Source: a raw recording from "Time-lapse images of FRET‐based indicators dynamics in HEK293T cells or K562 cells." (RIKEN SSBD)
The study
Clustered protocadherins are cell-surface adhesion proteins involved in neuronal self-recognition. The dataset tests, by acceptor-photobleaching FRET, binding of tagged protocadherins between cells. The collection compares original with optimized linkers and matched with mismatched pairs.

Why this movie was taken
It is one of several recordings of a mismatched pair with optimized linkers. Two separately transfected live human HEK293T populations were mixed and imaged 24 h later. One expresses mouse γB2 with mTurquoise2 in EC1 (donor); the other a γB2 chimera, with EC2-EC3 from γA3, carrying Venus in EC5 (acceptor). Both lack the intracellular domain. Top panel, cyan: donor, 405 nm excitation. Bottom, yellow: acceptor excited directly at 515 nm, not a FRET channel. Both show the same 27.6 x 7.2 µm field, one confocal plane, 60x. 60 frames, about 1.04 s apart, 0 to 61.6 s. Between frames 10 (9.4 s) and 11 (10.5 s) a 515 nm pulse was aimed at an undrawn 2.8 µm circle, about 79% from the left and 50% from the top of each panel. Donor brightening there would indicate FRET. Lightly smoothed and enlarged 3x; fixed contrast per channel; no drift or fading correction; temperature unknown.

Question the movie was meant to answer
After the acceptor is bleached in the spot, does the donor signal there change or not, and how does each channel behave inside and outside the spot over the minute?

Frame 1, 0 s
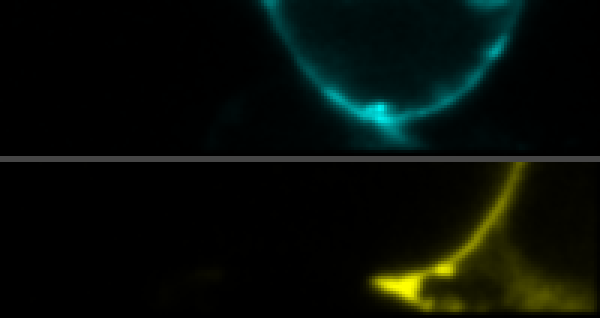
Two HEK293T cells meet here, each displaying a different protocadherin. In other work, clustered protocadherins from facing membranes bind antiparallel through EC1-EC4, with EC1 meeting EC4 and EC2 meeting EC3, and the EC2-EC3 match largely sets specificity. In such a dimer, mTurquoise2 on EC1 would lie near Venus on the partner's EC5, allowing donor energy to transfer. The chimera's γA3 EC2-EC3 should disfavour this pairing. Bleaching Venus tests it: bound donors would brighten, while unbound donors should not. Without intracellular domains, any binding reported is extracellular.

Before the bleach, the donor γB2 outlines a rounded cell, with a dim interior and little signal beyond its edge. The Venus cell lies against that cell's lower right flank, where its membrane follows the same curve, and the planned spot falls on this shared border. The donor is not clearly richer there than on its free left side, apart from a small bright patch higher on the flank, so there is no obvious accumulation at the contact. The brightest Venus sits at the acceptor cell's tapered corner, close to a donor-rich patch, probably folded or piled-up membrane. Hazier Venus deeper in that cell may be internal or out-of-focus protein. Overlap shows close apposition, but light microscopy cannot resolve binding.

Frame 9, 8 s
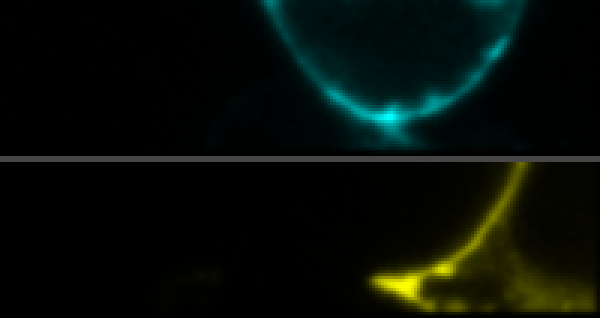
The donor cell's surface keeps moving at its lower edge while the contact itself holds steady, giving a usable pre-bleach baseline. The donor-rich patch at the bottom of the cell goes from two-lobed to compact to elongated and back within seconds. Beside it, a γB2-rich bulge on the inner side of the membrane becomes clearer by about 1 s, persists, and slides roughly 0.6 µm toward the cell's bottom by 8 s. The neighbouring Venus-rich corner barely changes shape, so this is probably the donor cell's own membrane folding or ruffling, or vesicles just beneath it. Redistribution of γB2 by binding would not need to look like this.

Along the middle of the shared border, both proteins stay in place, with no visible build-up; the donor varies by only 1 to 2% between frames, and Venus falls by a few percent at most from imaging. The bulge starts right at the lower margin of the planned spot and ends nearly 1 µm outside it, and the small flank patch sits at the opposite margin, so movement of either could mimic a local donor change.

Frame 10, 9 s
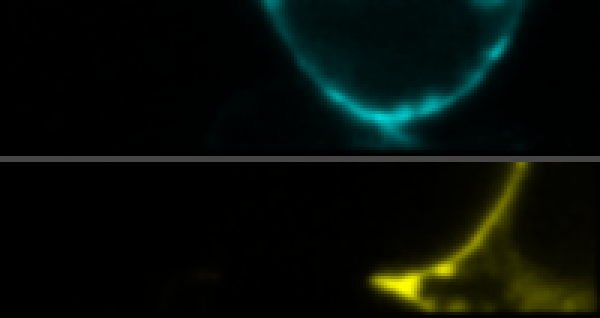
The system is still at its pre-bleach baseline, and this is the last look at the contact before the Venus pulse. Only the donor cell's lowest edge changes: the compact γB2-rich patch loses its bright peak and spreads along the membrane toward the neighbouring bulge, farther in that direction than its wandering of the previous seconds. The γB2 summed over this stretch of membrane is hardly changed, so it is redistributed rather than lost, as when a fold or ruffle flattens or a vesicle slides beneath the membrane, though one plane cannot prove which. The adjacent Venus-rich corner keeps its shape, so nothing indicates that the partner cell is driving the movement.

Along the shared border within the planned spot, γB2 and the chimera are essentially unchanged, and the flank patch and bulge stay near its edges. A donor rise that appears with the bleach and is confined to this stretch would therefore stand out, whereas flickering at the cell's bottom would say nothing about binding.

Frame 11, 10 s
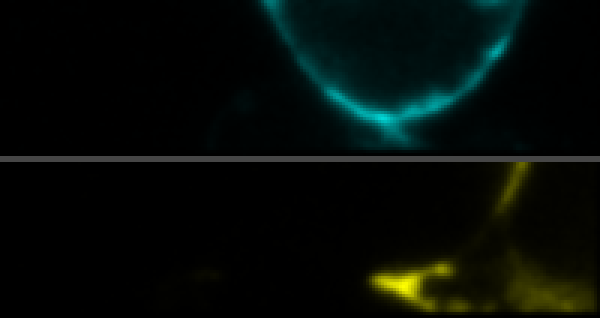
The pulse has destroyed nearly 90% of the Venus fluorescence on the chimera along the contact, yet γB2 on the facing membrane shows no matching rise. If many donors had been transferring energy to Venus, mTurquoise2 should have brightened at once along this stretch, as it does by about 30% in two recordings of the matched γB2 pair from the same dataset. Here the donor in the core of the spot stays within about 2% of its baseline, no more than its frame-to-frame scatter. The first post-bleach frame therefore favours little or no binding-dependent FRET, as expected from the mismatched EC2-EC3, although a change of a percent or two would be hidden.

The Venus line is now broken, with only a faint trace left. Bleaching also reaches beyond the aimed circle: the membrane just above has lost about half its Venus, and farther up and at the tapered corner about a tenth is gone. The Venus spot at the gap's lower edge loses nearly half, and the nearby haze inside the acceptor cell dims. The continuous donor outline shows that the donor membrane is still there.

The γB2-rich bulge just outside the spot spreads along the membrane, but the donor cell's bottom edge shifts too, so this probably continues the earlier ruffling.

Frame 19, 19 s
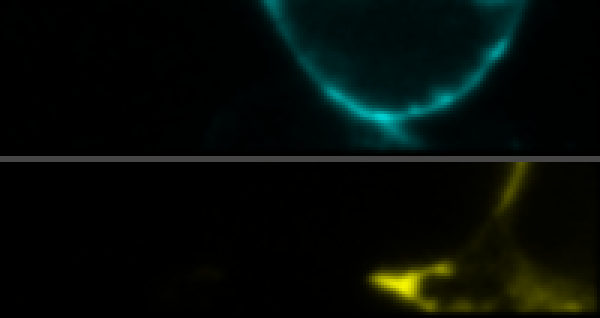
The chimera shows a small, early return and otherwise stays dark: Venus in the gap climbs from about 11% to 17% of its pre-bleach level, mostly within the first five seconds, then slows. The membrane farther above loses a few percent over the same seconds, which would fit a small mobile fraction exchanging along the surface; haze returning inside the acceptor cell adds some of the signal, and Venus recovering from a dark state is possible. Most chimera is not replaced, through slow diffusion or because it is held within its own membrane. Lack of recovery does not show binding to γB2.

With acceptors still depleted, γB2 in the middle of the bleached stretch stays within about 2% of baseline. Only the spot's lowest margin brightens, by about a quarter, and it does so gradually from 11 to 15 s. There the γB2 bulge slides back roughly 0.6 µm toward the spot, to where it lay at about 1 s. Release from energy transfer would have appeared at once and along the whole stretch, so this is membrane moving into the spot, and the reading of little or no detectable FRET is strengthened.

The spread-out bulge resolves by 14 s into this larger lump at the spot's margin and a small bead nearer the cell's bottom. Membrane folds or vesicles probably explain both, since stationary Venus nearby shows no matching change.

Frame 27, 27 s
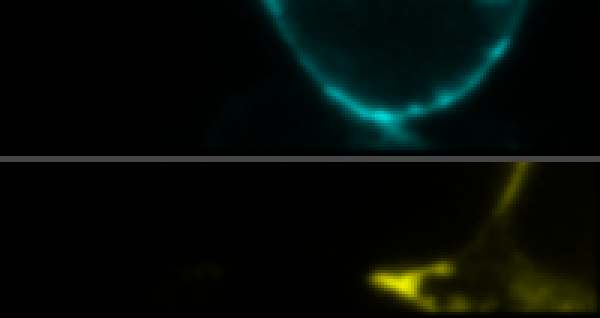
The contact has settled into a post-bleach plateau: the chimera is replaced slowly at best, while γB2 opposite the middle of the gap stays steady. The Venus line through the gap is perhaps slightly easier to trace by 27 s, but it holds under a fifth of its original signal, far dimmer than the membrane above. Any return is barely beyond frame-to-frame flicker, as slow lateral supply or a largely immobile pool would give. Neither would identify what holds the chimera there.

About 17 s after the pulse, γB2 in the middle of the spot remains within a few percent of baseline. The lower third brightens by about a tenth from 24 s, and its margin by more, but this excess grades into the γB2 lump beside it and arrives far too late for release from energy transfer. Little or no detectable FRET remains the best reading. The lump itself brightens around 22 s and dims again by 26 s, while the bead stays in place; that reversal fits membrane moving through focus.

Small Venus-rich spots at the acceptor cell's lower edge fade or appear, probably vesicles or membrane folds moving through the plane, while its tapered corner holds its shape and slowly fades with imaging.

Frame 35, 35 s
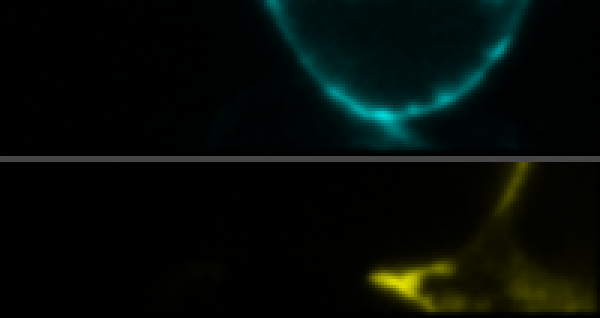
The contact stays on its post-bleach plateau: about 25 s after the pulse, the chimera has barely been replaced, and γB2 opposite the middle of the gap is at its pre-bleach level. Only the lower third of the spot keeps a γB2 excess, of about 10% rising to nearly 30% at the margin, continuous with the lump of donor membrane beside it, so it does not report lost energy transfer. The Venus line remains a faint trace, still ending fairly sharply where the less bleached membrane above begins, so the slight gain suggested at 27 s has not grown.

In other work in HEK293 cells, LI-cadherin, which lacks cytoplasmic anchoring, diffuses freely as a cis dimer and refills bleached contacts within a few minutes, whereas up to 90% of E-cadherin in mature contacts can be immobile (PMC3478510). The plateau here is closer to the second case, although bleaching through the depth of an edge-on membrane and beyond the circle would also slow resupply. Cis pairing through EC5-EC6, which needs no γB2 partner, is one guess, but simple cis dimers alone need not stop diffusion; larger assemblies would be required.

The lump and bead persist with small fluctuations, and the Venus spots along the acceptor cell's lower edge blend into a more even band, probably membrane or vesicles shifting through focus. Neither change bears on binding.

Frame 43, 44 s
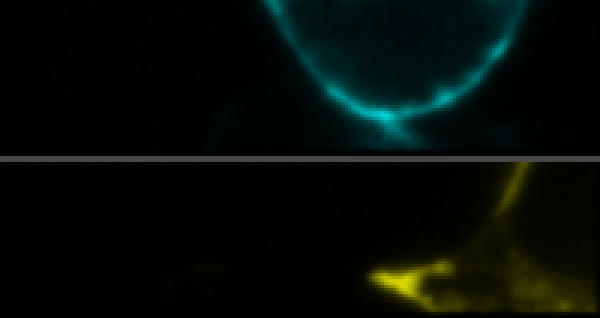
The contact stays on its plateau. About 34 s after the pulse, bleached chimera still occupies most of the gap, and γB2 on the middle of the facing stretch holds its level. The faint Venus trace is no easier to follow than at 35 s, and the less bleached membrane above still ends fairly sharply, so lateral supply from there remains slow or blocked. With the acceptor depleted this long, a delayed donor rise becomes less likely, although slow donor fading could hide a change of a few percent.

The donor cell's membrane changes only around the lump and bead. Within the spot, the γB2 excess in the lower third eases from about 12% to 6% while Venus stays bleached, and the margin next to the lump stays bright; shifting membrane explains this better than binding. The small γB2 bead near the cell's bottom, present through 43 s though it blurs at times, merges into a smoother outline at 44 s, while the larger lump stays. The bead was probably a fold flattening or a vesicle leaving focus; one frame cannot show whether it is gone for good. The neighbouring Venus-rich corner keeps its shape, so nothing ties this to the acceptor cell.

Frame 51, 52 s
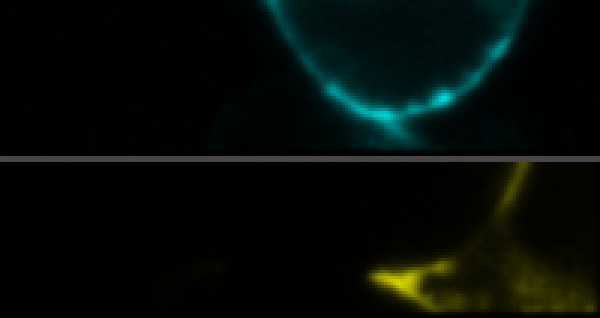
The contact remains on its post-bleach plateau. About 42 s after the pulse, γB2 facing the depleted chimera still shows no rise beyond a few percent in the middle of the spot, and the earlier excess in its lower third has largely gone, so little or no detectable FRET remains the best reading. The Venus line can be traced faintly across the gap but stays far dimmer than the membrane above, so any resupply of unbleached chimera is still very slow.

The donor cell's membrane keeps remodelling at and beyond the spot's lower margin. The γB2 lump brightens by about 15% at 45 s, roughly keeps that level, then becomes more compact and brighter again at 52 s. Release from energy transfer should have appeared with the bleach, so this late, stepwise change is more probably a fold or vesicle entering focus or gathering γB2-rich membrane. The small bead beside it reappears by 51 to 52 s, so its merging at 44 s was not a permanent loss; it probably left the focal plane or flattened for a few seconds. The neighbouring Venus-rich corner holds its shape throughout.

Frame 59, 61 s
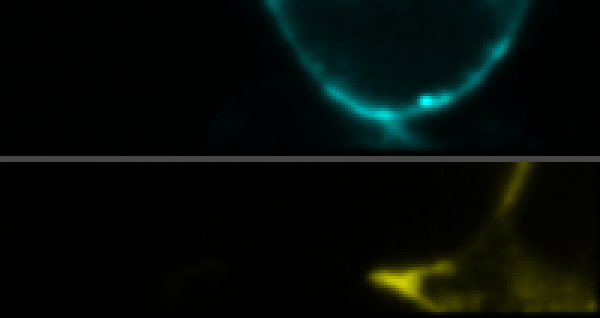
The contact ends the minute on its plateau: about 51 s after the pulse, the depleted chimera has barely been replaced, and γB2 opposite it shows no rise beyond a few percent confined to the spot. Little or no detectable FRET therefore remains the best reading, as expected for mismatched EC2-EC3. It does not exclude weak or rare binding.

The donor cell now shifts γB2-rich membrane away from the bleached stretch. The small bead fades by 55 s, while the lump's bright core brightens by 56 s and moves roughly 0.8 µm toward the cell's bottom, leaving a dimmer tail by 60 to 61 s. As it leaves, the γB2 excess at the spot's lower margin falls from about 24% to 4% although Venus there is still bleached. This is a useful internal test: donors released from energy transfer would have stayed bright, so that excess belonged to the moving membrane. The shift suggests a fold or a vesicle beneath the membrane moving within the plane, not only through focus; the bead may have joined it. The Venus-rich corner stays put, so the acceptor cell shows no matching movement.

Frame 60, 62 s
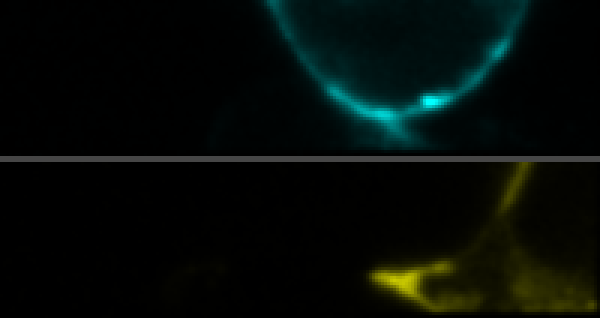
The contact shows no new response in the last second: the bleached chimera remains a faint trace below the brighter upper membrane, and γB2 opposite it keeps its level. With no sustained donor rise beyond a few percent in the middle of the spot in the roughly 51 s since the pulse, little or no detectable FRET is still the best reading for this mismatched pair.

Only the donor cell's γB2 lump changes. Its bright core broadens back toward its tail by about 0.3 µm, so the two look more like one body, much as they did at 58 to 59 s. The lump as a whole stays where its slide had carried it, so this is flicker of a fold or vesicle around its new position, not a return toward the spot. Because the tail ends close to the spot's edge, this region should be left out when measuring the donor. The Venus-rich corner holds its shape, so the acceptor cell shows no matching movement.

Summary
Two HEK293T cells lie against each other, one displaying γB2 with mTurquoise2 on EC1, the other a γB2 chimera with Venus on EC5. In other work, facing protocadherins bind antiparallel through EC1-EC4, with EC2-EC3 generally enforcing specificity (PMC5001838), which would bring these tags close. The γA3 EC2-EC3 should disfavour that pairing.

From 0 to 9.4 s, both proteins lined the contact without obvious enrichment, while γB2-rich membrane shifted at the donor cell's bottom. By 10.5 s the pulse had removed nearly 90% of Venus along the contact; the membrane just above lost about half, the tapered corner about a tenth. γB2 in the middle of the spot showed no step. Venus in the gap rose from about 11% to 17% of its original level within some ten seconds, then stayed below a fifth to 61.6 s. A γB2 bulge slid against the spot's lower margin and resolved into a lump and bead by 14 s. The lump brightened at 45 and 52 s, then moved about 0.8 µm toward the cell's bottom by 61 s.

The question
The donor does not change with the bleach. Comparing 9.4 with 10.5 s, Venus collapses in the spot while γB2 in its core stays within about 2%, its frame-to-frame scatter. In two matched γB2 recordings of the dataset, a similar Venus loss raises the donor about 30% at once, so this test would have shown comparable FRET. Two other recordings of the mismatched pair also lack a clear step. This favours little or no detectable FRET, consistent with mismatched EC2-EC3. It cannot exclude a few percent, masked by donor fading or residual Venus: the core drifts slowly by up to a few percent, not as a step.

Inside the spot, the lower margin does brighten by about a quarter, but over several seconds, as the lump arrives, and it falls back when the lump leaves while Venus is still bleached. That is membrane movement, not unquenching. Outside, the donor changes are local movements plus slight fading, and Venus declines steadily after the pulse at the corner, upper membrane and interior alike, probably through imaging fading.

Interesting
1. After a small early return, the chimera barely refills the gap, although it lacks its intracellular domain. Extracellular assembly may restrict it, or bleaching beyond the circle and through the membrane's depth may deplete the supply. Simple cis pairing may not suffice, since LI-cadherin cis dimers diffuse freely in other work (PMC3478510). The matched recordings show similarly little return, so it is not special to this mismatch. The slow return is fairly certain; its cause is not. FRAP on contact-free membrane, with and without cis-interface mutations, would test this.

2. The donor cell's γB2 lump fluctuates, brightens and moves along the membrane without a matching Venus structure. It could be a fold or an endocytic or secretory vesicle. The movement is clear; its identity is a guess. It also shows how a moving structure can imitate a donor rise. Z-stacks with a membrane dye and endosome markers would separate these.

3. Both signals are strong near the acceptor's tapered corner, where a γB2 tail leaves the donor's round outline. This could be a shared protrusion or piled-up membrane, although spectral bleed-through could contribute. I have low confidence in any binding there. Single-label controls, 3D imaging and acceptor bleaching at the corner would test it.

